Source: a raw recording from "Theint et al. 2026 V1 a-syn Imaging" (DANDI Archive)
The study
Lewy body dementias involve alpha-synuclein aggregates in cortical neurons and impaired visual perception. Thy1-jRGECO1a mice received alpha-synuclein pre-formed fibrils, which seed aggregates, or a control solution in primary visual cortex (V1), and were imaged awake through a cranial window over the following months. The study asks how this pathology affects spontaneous and visually evoked neuronal activity.

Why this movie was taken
It is one of many recordings in that series, not chosen for what it shows, and may be uneventful. Mouse 904, awake and head-fixed, faces a black screen 6 months after injection; which injection it got is not stated. Upper layers of V1 are imaged. jRGECO1a, a red calcium indicator, brightens in neurons and their processes when they fire; this channel does not report aggregates. Left: fluorescence. Right: rise above baseline (dF/F, 0 to +81%) in the same field; faint flickering grain is photon noise. The 59.6 s excerpt has 150 frames, 0.4 s apart, each averaging four raw 10 Hz frames, so fast events are blurred. Pixels are 1.1 µm. Frames are aligned, but motion in depth remains; bleaching is uncorrected. Orientation may be rotated or mirrored.

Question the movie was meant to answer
Without a patterned visual stimulus, which cells in this field change in brightness, how often, and do they do so separately or together?

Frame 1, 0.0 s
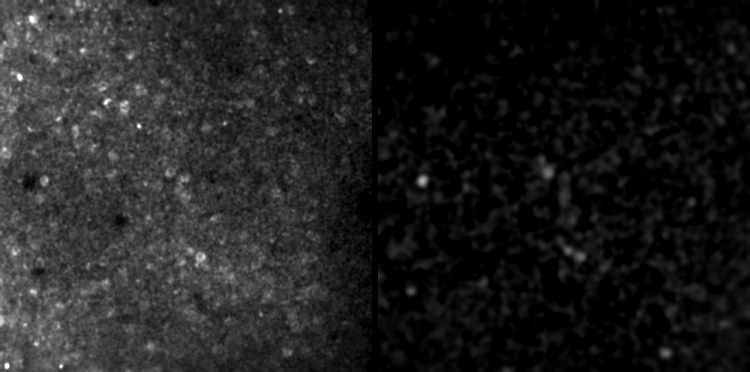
This is a patch of upper-layer primary visual cortex in an awake mouse, where excitatory pyramidal neurons, the main cells expressing under Thy1, sit in a dense mesh of dendrites and axons. When a neuron spikes, voltage-gated channels admit calcium; jRGECO1a binds it and brightens quickly, then dims within a few hundred milliseconds as calcium is cleared (half-decay 0.11-0.18 s after visual responses in anaesthetised Thy1-jRGECO1a V1, PMC6181368). A short burst can therefore vanish within one or two of our 0.4 s samples. Several cell bodies appear as rings because the indicator carries a nuclear export signal. The dark round gaps are probably blood vessels, and the compact, steadily bright specks may be indicator trapped in lysosomes, as reported for jRGECO1a elsewhere (PMC4846379, PMC6181368).

With no patterned image, activity must come from recurrent cortical circuits, thalamic drive and arousal or movement signals. The recording asks whether cells fire alone or together; the injection is unknown, so it cannot by itself reveal an effect of synuclein.

Now most of the field is near baseline, with a sparse subset elevated. The clearest is a ring-shaped neuron beside a vessel; two small neighbouring groups near the centre and a few isolated cells are weaker. Their shared elevation hints at coactivity, but one frame cannot say whether calcium is rising or decaying, or whether the cells began firing together.

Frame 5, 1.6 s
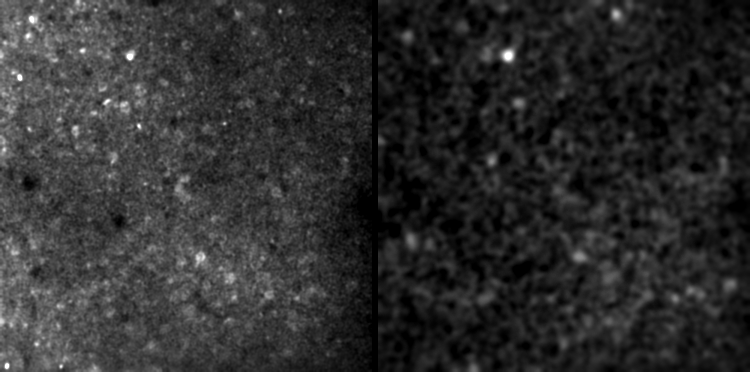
Activity has passed to a different sparse set of neurons. The vessel-side ring and its companions fall to near baseline by 0.4 s, a few separate cells rise at 0.8 s, and by 1.2 s one cell in the upper part of the field switches on within a single frame. It is still the strongest signal at 1.6 s, about 60% above its own surroundings, which fits continued spiking loading its cytoplasm with calcium faster than it is cleared. Most of the 0.8 s cells have already faded, so these neurons are largely taking turns.

The vessel-side ring nearly vanishes from the fluorescence too. The vessel beside it and the surrounding texture stay put, so the tissue has probably not moved: this neuron is simply too dim at rest to stand out, and becomes visible when calcium fills its cytoplasm.

Between the somata, a weak, diffuse rise spreads over much of the field from 1.2 s and reaches about 6% far from any firing cell by 1.6 s. Dendrites and axons are probably carrying shared input, perhaps with a change in arousal. In mouse V1, neuropil calcium fluctuates coherently over at least 200 µm (PMC5519560), which fits so broad a signal.

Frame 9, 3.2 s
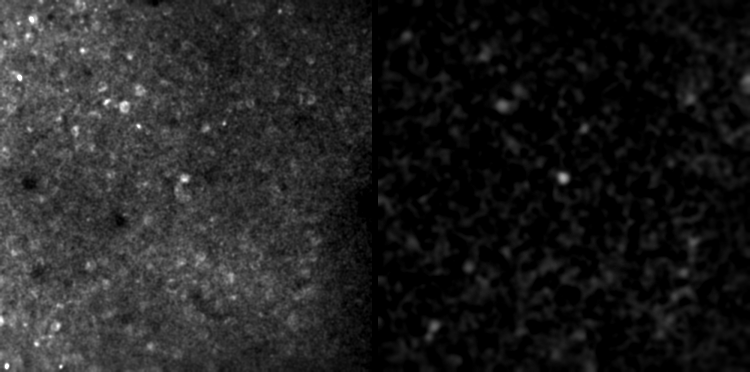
The network reaches a brief, wide coactive moment at 2.0 s and then returns to sparse firing. The upper cell fades by then, just as two neurons near the centre of the field brighten to roughly 80-90% above their surroundings, with a small group in the lower left and several weaker cells: about a dozen somata in all. The signal between them peaks in the same frame, so the cells probably share an input. One of the two central neurons has lost most of its rise by 2.4 s, the other by 2.8 s. The faster one still shows as a faint ring, so calcium clearance after a short burst explains its fade.

Each of the two has a close neighbour that is weakly raised at 2.0 s and then brightens separately, one at 2.8 s and the other at 3.2 s. Shared input with independent spiking is one possibility, though two pairs could coincide by chance. An upper cell stays raised from 2.0 to 3.2 s at about 30-40%, long enough that it is probably spiking repeatedly.

The diffuse signal between somata drops at 2.4 s and keeps subsiding, having lasted about 1.2 s; passing shared input fits this.

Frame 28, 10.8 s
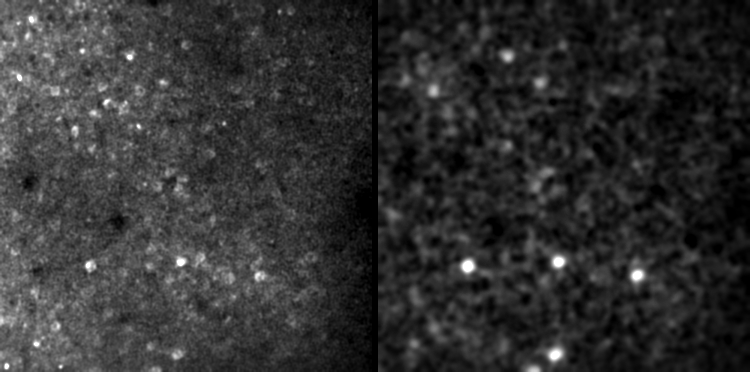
The network swings between scattered firing and near silence, then enters its widest coactivity so far. About a dozen weakly raised cells coincide at 3.6 s. One neuron below centre, already active at 2.0 s, fires again at 4.4 s and more strongly at 7.2 s. An upper neuron rises at 4.8 s, peaks at 5.2 s and decays over more than a second; the same cell is active again from 9.2 s and peaks at 10.4 s. Some cells therefore fire in repeated bursts seconds apart. At 9.6 s almost no soma is above baseline.

At 10.8 s four well-separated neurons in the lower half are strongly raised, one beside the cell that burst repeatedly, along with a fifth at the lower edge and several weaker upper cells. They do not all start together: the rightmost began at 10.0-10.4 s, while the other three switch on within one frame. Such spacing suggests common recurrent or arousal-related drive joining cells already firing.

Signal between somata rises too, by about 8% far from the firing cells. The ring-shaped cell and dark gap near the centre stay in place, so a shift in depth is an unlikely cause. Running could contribute, though it affects fewer V1 excitatory neurons in darkness than during visual stimulation (28% against 47%, PMC5030095).

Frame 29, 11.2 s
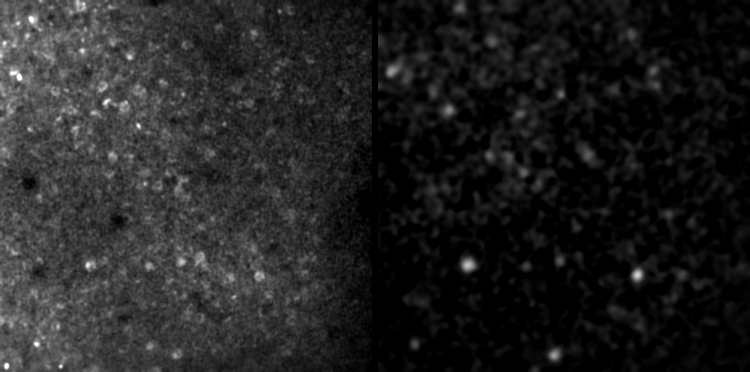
The coactive group is already switching off, and its members leave at different rates, so the shared activity was a brief event rather than a sustained up-state. Of the four neurons strongly raised at 10.8 s, the middle one keeps only about a third of its rise at 11.2 s, the ones to its left and right keep about 60-65%, and the lower one about half; the cell at the very edge is gone. With this indicator a single short burst should leave little after 0.4 s, so the slower members probably kept spiking, or began later within the previous frame, which 0.4 s averaging cannot separate. The middle neuron remains visible in the raw fluorescence as a dimmer soma, so calcium clearance explains its fall.

The signal between somata falls too, consistent with a passing shared input or arousal change. The raised upper cells fade while different ones rise weakly, so membership turns over even as the event ends.

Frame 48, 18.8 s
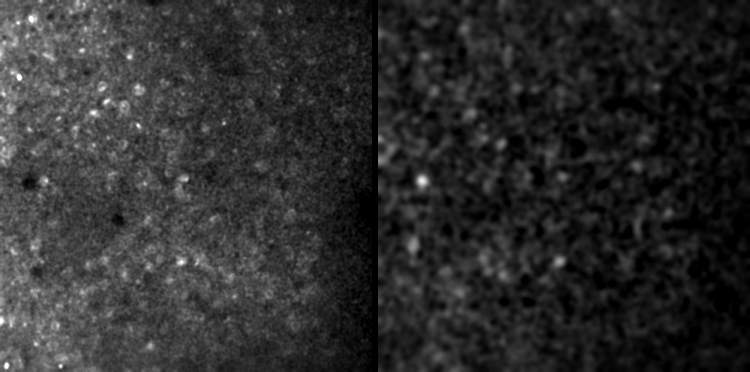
The network hands over from the coactive group to one strongly firing cell, goes quiet, restarts with scattered cells, then partly re-engages the earlier group. At 11.6 s an upper-left neuron switches on within one frame and becomes the strongest signal, staying high at 12.0 s, while the lower neurons fade; they are back to baseline by 12.4 s. About a dozen weak cells coincide with a diffuse rise at 12.8 s, yet at 13.6 s only one upper cell is clearly raised. Small, changing sets follow: two upper cells and a central one at 15.2 s, a few cells above centre at 16.4 s, and a strong upper neuron at 16.8 s that had fired at 10.4 s.

At 17.6 s several separated lower-half neurons are raised together, including the left and right members of the 10.8 s group; by 18.0 s about 13 cells are active. The middle member returns at 18.8 s, as a vessel-side neuron becomes strongest. Recurrent connections or common input could re-recruit such cells, but they do not return in the same frame, and two episodes cannot establish an ensemble.

Signal between somata climbs from 17.6 s and stays high to 18.8 s, accompanying this coactivity, as arousal-linked or other shared input would. The resting pattern of silent cells is unchanged, so displacement is unlikely to have brought these neurons back.

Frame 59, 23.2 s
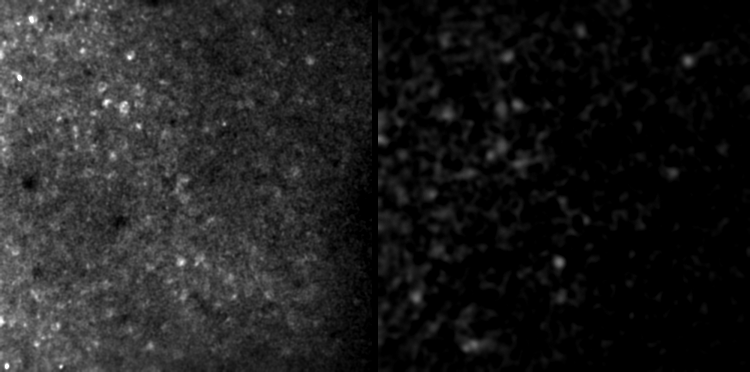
The network thins out, restarts with scattered cells, and re-enters a broader active phase that ends within a frame or two. The vessel-side neuron is falling at 19.2 s and back to baseline by 19.6 s. Separated cells rise at 20.8 s, including an upper ring-shaped neuron that peaks at 21.2 s and is still raised at 21.6 s, when a lower neuron becomes the strongest signal. That neuron is near baseline in the frames on either side, so it probably fired one short burst.

At 22.4 s about eleven cells rise weakly together with the signal between them, which reaches about 10% far from any firing cell. The vessel-side neuron rejoins weakly. By 22.8 s it is fading while the lower-central neuron raised at 18.8 s fires again; that cell is still up at 23.2 s, by which time most others have fallen. Some cells are therefore recruited repeatedly, but not always together. Input reaching many dendrites and axons at once, then ending, would explain the broad rise and fall. The signal fades a little later in the left half than in the right, and the silent somata keep their places, so a passing input fits better than movement.

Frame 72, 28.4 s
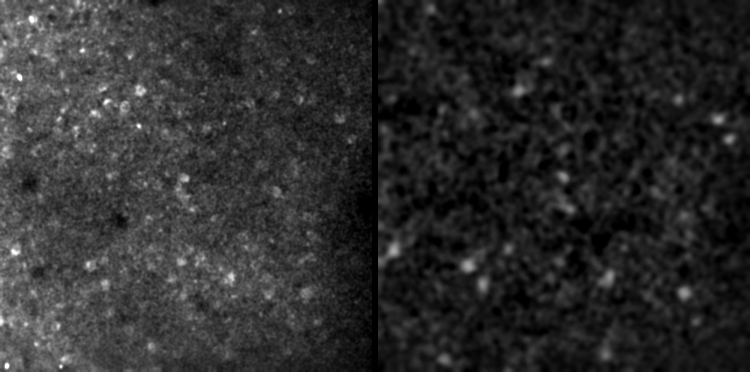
The network thins out to near silence, then recruits cells across the whole field, about as widely as at 10.8 s. At 24.0 s an upper neuron is strongest, with a lower-central cell near the one active at 23.2 s; by 24.8 s the upper neuron is near baseline and another, farther toward the upper left, has taken over. At 25.6 s almost nothing is raised. About ten cells, led by one upper-central neuron, rise briefly at 26.4 s and are gone a frame later.

One lower-right neuron begins to rise at 27.2-27.6 s, and several central cells follow at 28.0 s. By 28.4 s about fourteen well-separated somata are raised, including the upper neuron from 24.0 s. That cell therefore fires both alone and with the group. Most joined within 0.8 s, and the members changed between 28.0 and 28.4 s, which suggests shared recurrent or arousal-linked drive reaching cells that each fire briefly.

Signal between somata rises in step, to about 6% far from the firing cells. The silent cells keep their resting pattern, so these scattered onsets probably reflect spiking rather than a change of focus.

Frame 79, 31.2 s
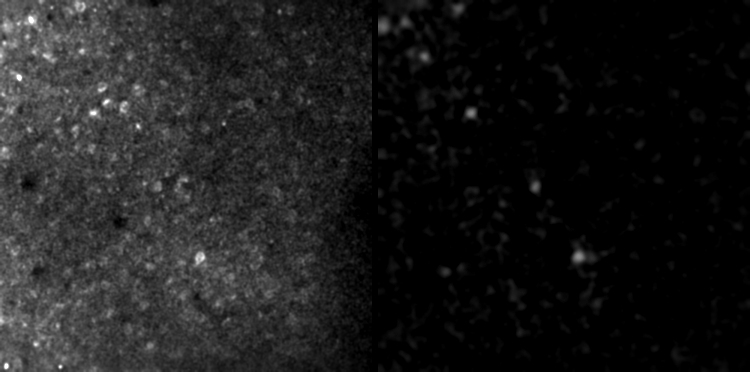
The wide coactive event breaks up, but the shared signal continues and a second wide set of cells joins it. By 28.8 s most of the first group is near baseline, although one lower-right member is still rising. A lower-central neuron that had been silent switches on strongly within that one frame and has lost most of its signal by 29.2 s, which fits a short burst. At 29.6 s an upper neuron becomes strongest, beside another upper cell, a central one and a few weaker lower-right cells. At 30.0 s the central neuron peaks and about sixteen somata are raised, the most so far. The upper and central neurons remain clearly raised at 30.4 s and are down by 30.8 s, so they probably spiked longer or repeatedly.

Signal between somata stays high from 28.4 to 30.0 s, about 1.6 s, and is strongest at 29.6 s, when only about six local cells fire. Dendrites and axons may therefore carry ongoing input that drives few local cells to spike at some moments and many at others. It then falls, earlier in the right half than in the left, leaving little by 31.2 s except a newly raised ring-shaped neuron below centre and a few weaker cells. That order could reflect input ending at slightly different times across the patch; the silent somata keep their positions, so tilting is not needed.

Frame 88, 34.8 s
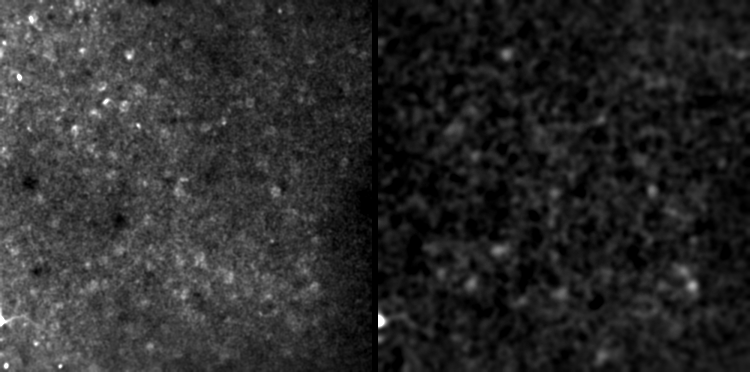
The network recruits scattered neurons across the field at 32.0 s, falls silent, restarts with one strong cell, then begins re-engaging. The ring-shaped neuron below centre has dimmed by 31.6 s while its close neighbour starts to fire, peaking at 32.0 s and near baseline 0.4 s later, so adjacent cells can take turns. An upper-left neuron stays strong through 32.4 s, suggesting more or longer spiking, and is down by 32.8 s. Almost no soma is raised at 32.8 or 33.6 s. At 34.0 s an upper-central neuron jumps to about 70% above its surroundings within one frame and has mostly cleared by 34.4 s.

From 34.4 s signal between somata returns, and by 34.8 s several lower-half neurons rise weakly, again fitting shared drive. A structure at the lower-left edge brightens at 34.4 s together with a thin, curved process, both stronger at 34.8 s. This is probably a neuron mostly outside the field whose calcium rises in its neurite too; the cells around it do not shift.

At 32.4 s the diffuse signal declines gradually from left to right across the field, as it did when the 30.0 s phase ended. Broad input fading at slightly different times across the patch would do this, although nothing here measures that input.

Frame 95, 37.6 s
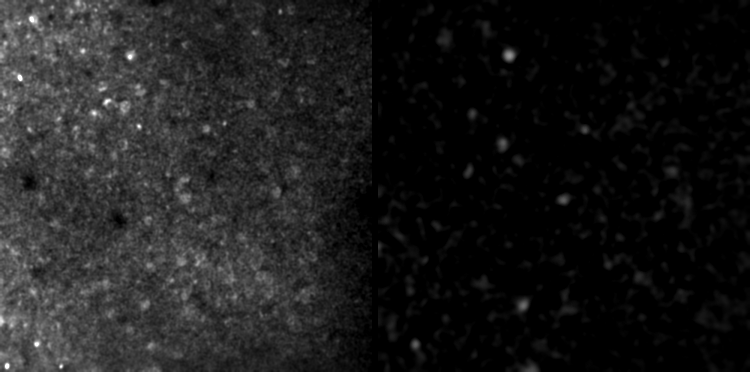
The network passes its activity from a lower-half group to scattered single cells, and by the end the neurons fire against a quiet background. At 35.2 s two separated lower-right neurons become the strongest; one has lost most of its signal by 35.6 s, while the other fades more slowly, consistent with more or longer spiking. A ring-shaped neuron below centre follows weakly at 35.6 s and an upper-central cell at 36.0 s. At 36.4 s that ring-shaped neuron fires hard, almost 90% above its surroundings, with a cell near the upper edge, and is nearly back down one frame later. An upper neuron and a right-side neuron, both weakly raised around 34.8-35.2 s, go down and are up again at 36.8 s, so they probably fire in repeated bursts.

The signal between somata drops sharply across the field at 37.2 s, just as that upper neuron and another upper-left cell peak. Sparse spiking therefore does not require the diffuse rise, and a simple field-wide brightness change cannot explain these cells.

The left-edge structure dims over about a second, from 34.8 to 36.0 s, and its process fades with it while the neighbouring cells stay in place. A calcium rise clearing from one neuron and its neurite is the simplest reading.

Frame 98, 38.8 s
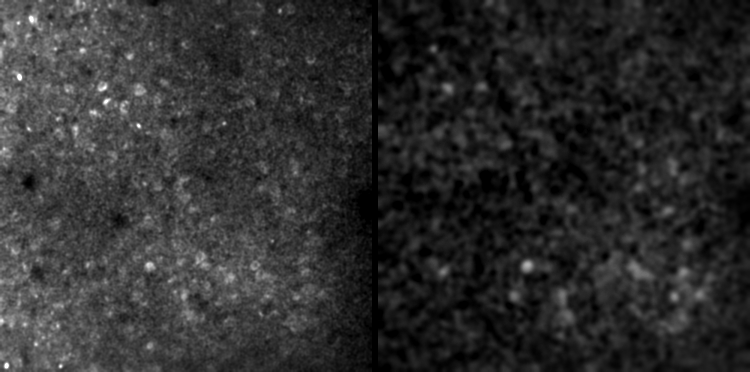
The network goes from one neuron firing hard against a nearly quiet background to a shared rise centred on the lower right. The upper neuron from 37.2-37.6 s fades as a nearby one switches on strongly by 38.0 s, almost doubling its brightness relative to its surroundings. This cell is dimmer at 38.4 s and near baseline by 38.8 s, yet its ring-shaped soma stays visible in the raw fluorescence. That fits a brief burst followed by calcium clearance.

From 38.4 s, lower-right somata rise weakly, and by 38.8 s a lower-central neuron becomes strongest within that one frame. Another lower-right cell, already raised at 38.0 s, fades as its neighbours rise, so membership is staggered.

The signal between somata returns at 38.0 s and is much stronger by 38.8 s, most of all in the lower right. Only about five somata there and elsewhere clearly exceed their own surroundings, so this is mainly a rise in dendrites and axons, with few local cells driven to spike. The silent cells keep their resting pattern, so a depth shift is not needed to explain it.

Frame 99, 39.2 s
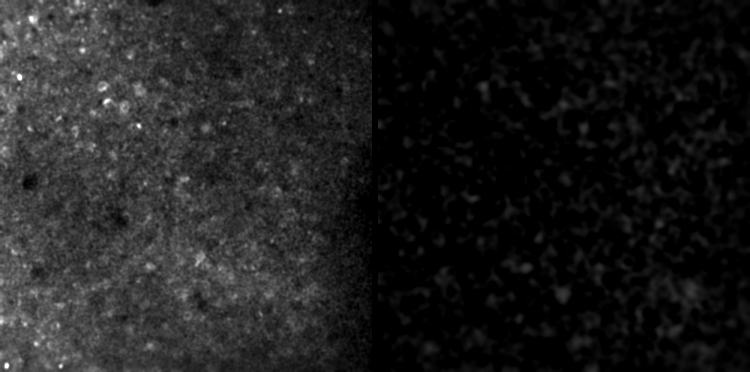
The network falls almost silent in a single 0.4 s step. The weak lower-right somata, the lower-central neuron and the signal between somata all fall together, leaving only a faint trace of that neuron, a weak patch just to its lower right and a diffuse remnant at the far lower right. No soma now stands clearly above its surroundings.

A loss this fast and this shared fits the end of a common input. This indicator loses half its signal in under 0.2 s in Thy1 mice (PMC6181368), so a short burst can clear within one frame, and cells that had risen only weakly need little time to reach baseline. The earlier coactive group at 10.8-11.2 s faded unevenly, probably because its members were far brighter and some kept spiking.

The somata that were not firing keep the same resting pattern before and after this step, throughout the field, so tissue movement is an unlikely cause. The lower-half rings look fainter because calcium has left them and their surroundings. The lower-central neuron is still faintly visible as a soma, which fits clearance after a brief burst.

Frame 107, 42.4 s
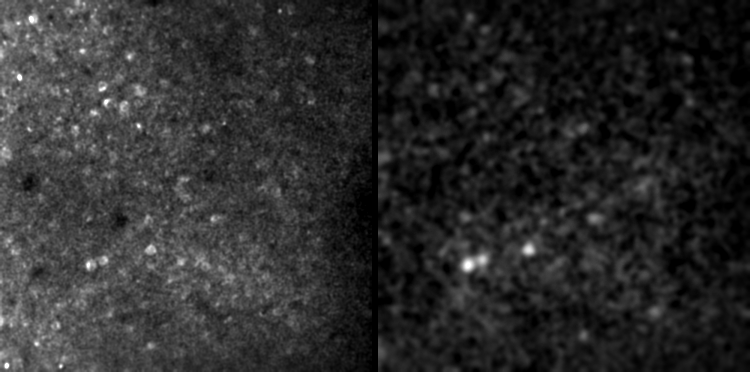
The network returns to sparse, repeated firing, then a small cluster switches on together. A right-side neuron rises strongly at 39.6 s, is at baseline at 40.4 and 40.8 s, and is up again at 41.2 and 41.6 s. A central cell rises weakly with it at 39.6 and 41.2 s. That central ring stays visible in the raw fluorescence at 40.8 s while both signals are down, so two bursts are the best reading, though two matches do not prove coupling.

At 40.4 s a few lower-left cells rise as the left-edge structure peaks; it is down 0.4 s later, a second brief calcium rise like the one at 34.8 s. Signal between somata returns at 41.6 s, and two upper-left neurons follow at 42.0 s.

By 42.4 s these have faded, and two touching lower-left neurons and a third nearby are raised by about 50-65% from baseline within one frame. The right member of the pair was already active alone at 40.4 s, so neighbours can fire separately or together. Shared local input is likely, since the cluster stands far above the diffuse rise around it and the silent cells nearby do not change.

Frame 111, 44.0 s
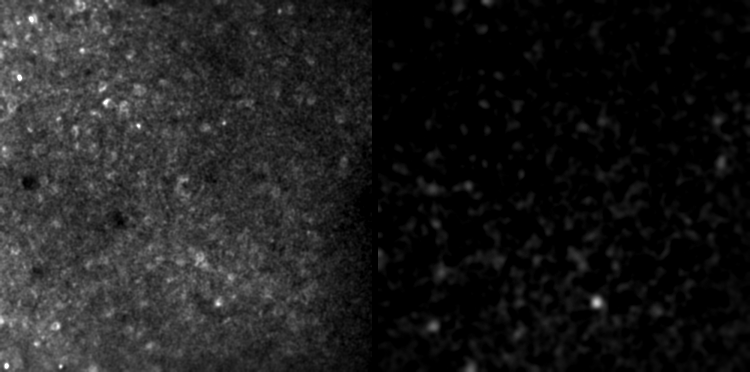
The lower-left cluster breaks up while many other neurons switch on, giving another moment of wide coactivity before the field goes quiet. By 42.8 s the right member of the touching pair is near baseline and the left is weaker, while the third cell stays strong and fades only by 43.2 s. Such different durations suggest each cell fired its own number of spikes.

A neuron beside a vessel rises at 42.8 s and is brighter at 43.2 s, as a lower-central neuron jumps from baseline to one of the strongest signals so far, with two upper-right cells and several upper-left ones. About sixteen somata are raised at 43.2 s, matching the maximum at 30.0 s, although the signal between somata had barely risen at 42.8 s, when about fourteen were already active. Local recruitment therefore can run ahead of the diffuse signal. The lower-central neuron is still strong at 43.6 s and near baseline at 44.0 s, but its soma remains faintly visible, fitting a large burst followed by clearance. The vessel-side cell falls from its peak to near baseline in one frame, as fast clearance allows.

At 44.0 s signal between somata falls across the field, yet another lower neuron, weak at 43.6 s, brightens against that fall, so it is probably spiking.

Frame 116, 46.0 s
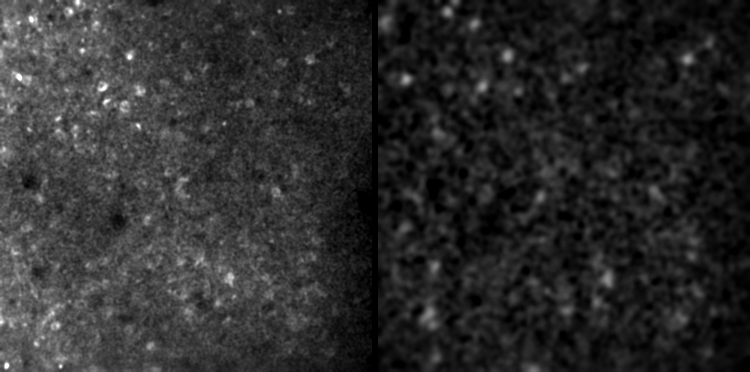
The network restarts from near silence: two nearby upper neurons fire in sequence, and activity then broadens across the field. The lower neuron from 44.0 s fades over about 0.8 s, longer than one short burst would last, so it probably spiked a few more times. One upper neuron begins to rise at 44.8 s, peaks at 45.2 s and is still raised at 46.0 s. Its neighbour, weak at 45.2 s, peaks at 45.6 s and has lost most of its signal 0.4 s later, yet its ring-shaped soma stays visible. Spiking at slightly different times therefore explains the pair; a synaptic link is possible but untested.

Signal between somata rises first in the left half at 45.2 s, then nearly everywhere by 46.0 s, when about ten scattered somata are weakly raised. Slowly building shared input, perhaps linked to arousal, would fit. The left-edge structure brightens again at 45.2 s, as it has several times before, which fits repeated firing by that neuron. Silent cells keep their resting pattern, so the weak coactivity probably includes real onsets, though it is less secure cell by cell than the two strong transients.

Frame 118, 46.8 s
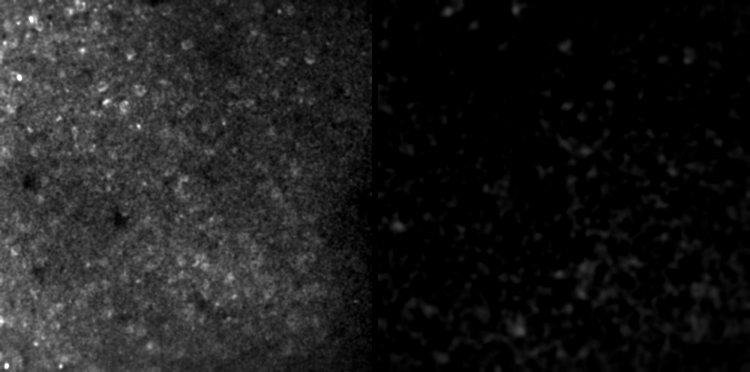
The network narrows from a weak, widespread rise to two firing neurons, then falls silent. By 46.4 s most of the scattered somata have faded, including the upper neuron still raised at 46.0 s. Two members far apart, one near the upper-left edge and one at the upper right, instead brighten from about 40% to 80-110% above their surroundings while the signal between somata wanes. That opposite change makes spiking the best explanation for both, so the earlier weak coactivity contained at least some real onsets. Their matched timing could reflect common input or chance.

By 46.8 s both are close to baseline. The upper-right soma remains visible as a ring in the raw fluorescence, fitting a short burst followed by calcium clearance. The diffuse signal is nearly gone too, except for a weak remnant mainly at the lower right, much as at 39.2 s. The silent cells look the same as before, so this quiet is probably a genuine pause in firing rather than a loss of focus.

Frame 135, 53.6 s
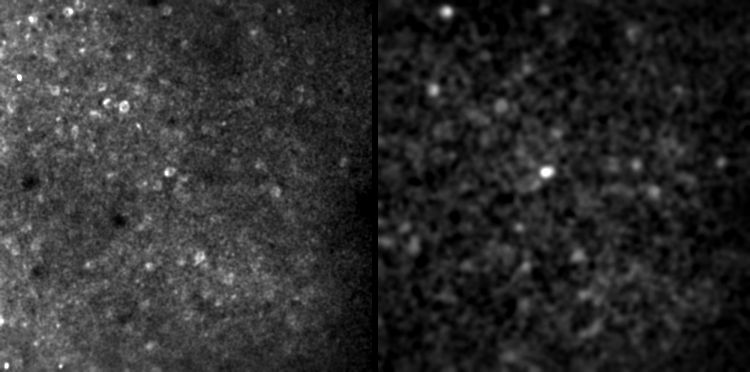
The network alternates between scattered firing, two sudden silences and two broad activations. At 48.0 s three central and lower-central cells rise as signal between somata returns. An upper-right neuron fires strongly at 48.4 s and again at 50.8 s; by 49.2 s a lower cell leads, and a left-side neuron bursts at 49.6 s. At 50.4 s only weak, scattered somata remain.

At 50.8 s about eleven well-separated cells are raised together, several by more than half, while the signal between somata stays below its usual level; at 51.2 s nothing is raised. So this coactivity lasted a single frame and did not need a field-wide diffuse rise. A lower-left neuron fires at 52.0 s, and separate central and lower cells are weakly raised at 52.4 s while the space between them stays dark.

By 53.6 s the diffuse signal covers nearly the whole field, and a central neuron far exceeds it, having begun to rise at 53.2 s; two upper-left neurons are also clearly raised. A right-side neuron weakly active at 50.4 s returns, probably by spiking again. Arousal-linked or other shared input could drive the wider rise. The cells that are not firing keep their resting pattern, so motion in depth is an unlikely source of it.

